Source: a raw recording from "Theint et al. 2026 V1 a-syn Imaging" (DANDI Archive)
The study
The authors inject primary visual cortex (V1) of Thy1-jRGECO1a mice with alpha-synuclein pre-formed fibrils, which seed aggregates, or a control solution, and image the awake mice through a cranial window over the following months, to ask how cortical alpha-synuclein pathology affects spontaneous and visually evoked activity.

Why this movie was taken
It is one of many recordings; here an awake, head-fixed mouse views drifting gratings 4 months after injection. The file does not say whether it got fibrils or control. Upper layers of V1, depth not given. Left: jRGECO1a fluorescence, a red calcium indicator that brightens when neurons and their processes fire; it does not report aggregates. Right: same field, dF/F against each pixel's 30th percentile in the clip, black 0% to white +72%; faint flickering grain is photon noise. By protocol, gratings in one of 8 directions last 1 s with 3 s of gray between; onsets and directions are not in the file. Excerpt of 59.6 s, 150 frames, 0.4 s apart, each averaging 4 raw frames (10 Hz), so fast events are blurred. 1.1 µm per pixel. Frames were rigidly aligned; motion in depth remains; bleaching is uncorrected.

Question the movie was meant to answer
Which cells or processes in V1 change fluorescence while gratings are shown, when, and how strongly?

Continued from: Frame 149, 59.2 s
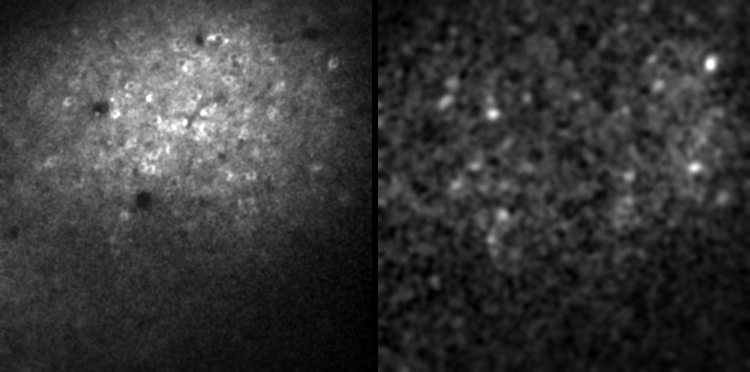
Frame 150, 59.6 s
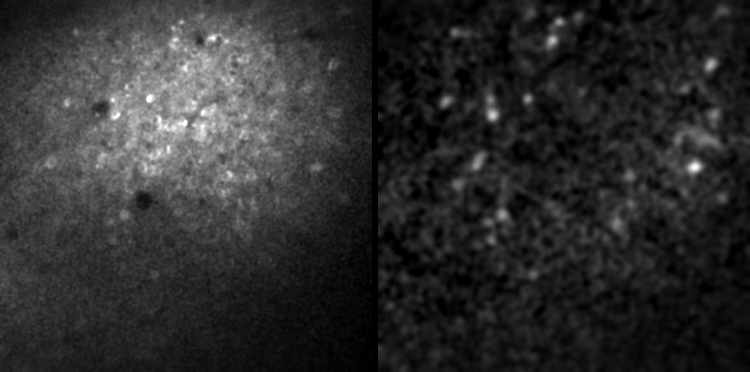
The response that began at 59.2 s continues in some neurons while the neuropil starts to fall. Neuropil drops from about 15% to 8% above baseline in the well-labelled region and less in the dimmer tissue. The top-right ring fades from the ceiling to about +48%, as clearance would allow once its firing slows.

The far-right soma holds its position and stays at the display ceiling while its surroundings mostly darken, which means sustained or repeated spiking, because the indicator would halve in under 0.2 s. A patch of neuropil just above it also stays raised, perhaps from local dendritic or axonal activity. The ring beside the upper-left vessel dims yet persists, and small spots appear around the top vessel, which also brightened late in earlier gratings, for example at 35.6 s. The vessels and central shadow are unchanged, so these cells need not be coming into focus.

A 1 s grating that began near 59 s would still be on, or just ending, so these cells are probably visually driven. The clip stops before the fall that followed earlier gratings.

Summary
Two sets of pyramidal neurons take turns in this V1 patch. Spikes admit calcium, which brightens jRGECO1a until the cell clears it; in Thy1-jRGECO1a V1 the signal then halves in about 0.11–0.18 s [PMC6181368], so calcium clearance can remove most of a signal between two 0.4 s samples. Every 4 s, at 3.2, 7.2, 11.2 s and so on to 59.2 s, one set of somata appears within a sample and lasts about 1.2 s, usually over raised neuropil. The field then falls, in most cycles to 4–12% below baseline, and recovers over 1–2 s. Other somata then fire, mostly one by one, and stop when the next set appears.

The vessels and the branched capillary shadow stay sharp and in place through these changes, so shifts in depth are not needed to explain cells appearing and vanishing, though small ones cannot be excluded.

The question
The movie answers much of it. Onsets are not in the file, but the 4 s rhythm places gratings at about 3–4 s of each cycle. A similar rhythm occurs in other grating recordings of this and two other mice, and not in the two spontaneous recordings examined, one from this mouse. The best visually driven cells are a soma below and right of the top vessel (11.2, 23.2, 43.2 and 55.2 s, about 50% above its surroundings each time and much weaker or silent in other trials), one beside the upper-left vessel (most trials, strongest at 7.2, 27.2, 39.2 and 55.2–59.2 s), one below the lower-left vessel (7.2 and 39.2 s), one at the top edge (23.2 and 55.2 s) and one at the far right (59.2 s). Several reach the +72% display limit. Neuropil and the whole field swing about 14% per cycle. Bursts elsewhere, such as the soma above the upper-left vessel at 6.8, 16.8–17.6, 25.2, 37.2, 44.8 and 53.2 s, fall between gratings. Directions, behaviour and treatment are unknown, so preferred directions and any effect of pathology remain untested.

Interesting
1. Driven and gap-active neurons barely overlap. Of 51 sites that brightened strongly, about 11 fired almost only in grating windows. Sites sorted on half the cycles kept their type in the other half: 39 of 40 later events of the first type fell in the window, against 1 of 88 of the second. Gap-active cells could be suppressed by gratings, or prefer other stimuli and follow arousal. Confidence in the separation is high, in its cause low. Test: compare long gray periods with gratings while recording running and pupil.

2. Response patterns repeat after 32 s, in all seven pairs of trials that can be compared, and the gap firing does not. Eight directions in a fixed order would do this, so the responses are probably direction- or orientation-selective. Confidence is moderate to high; a movement repeated with each stimulus is less likely. Test: align to the stimulus log.

3. The fall after each grating reaches poorly labelled tissue in proportion to its brightness. Withdrawn input or inhibition after the stimulus could cause it, as could a brightness change locked to the stimulus. Confidence is low to moderate. Test: image a calcium-independent marker at the same time, then compare the fall between fibril-injected and control mice.

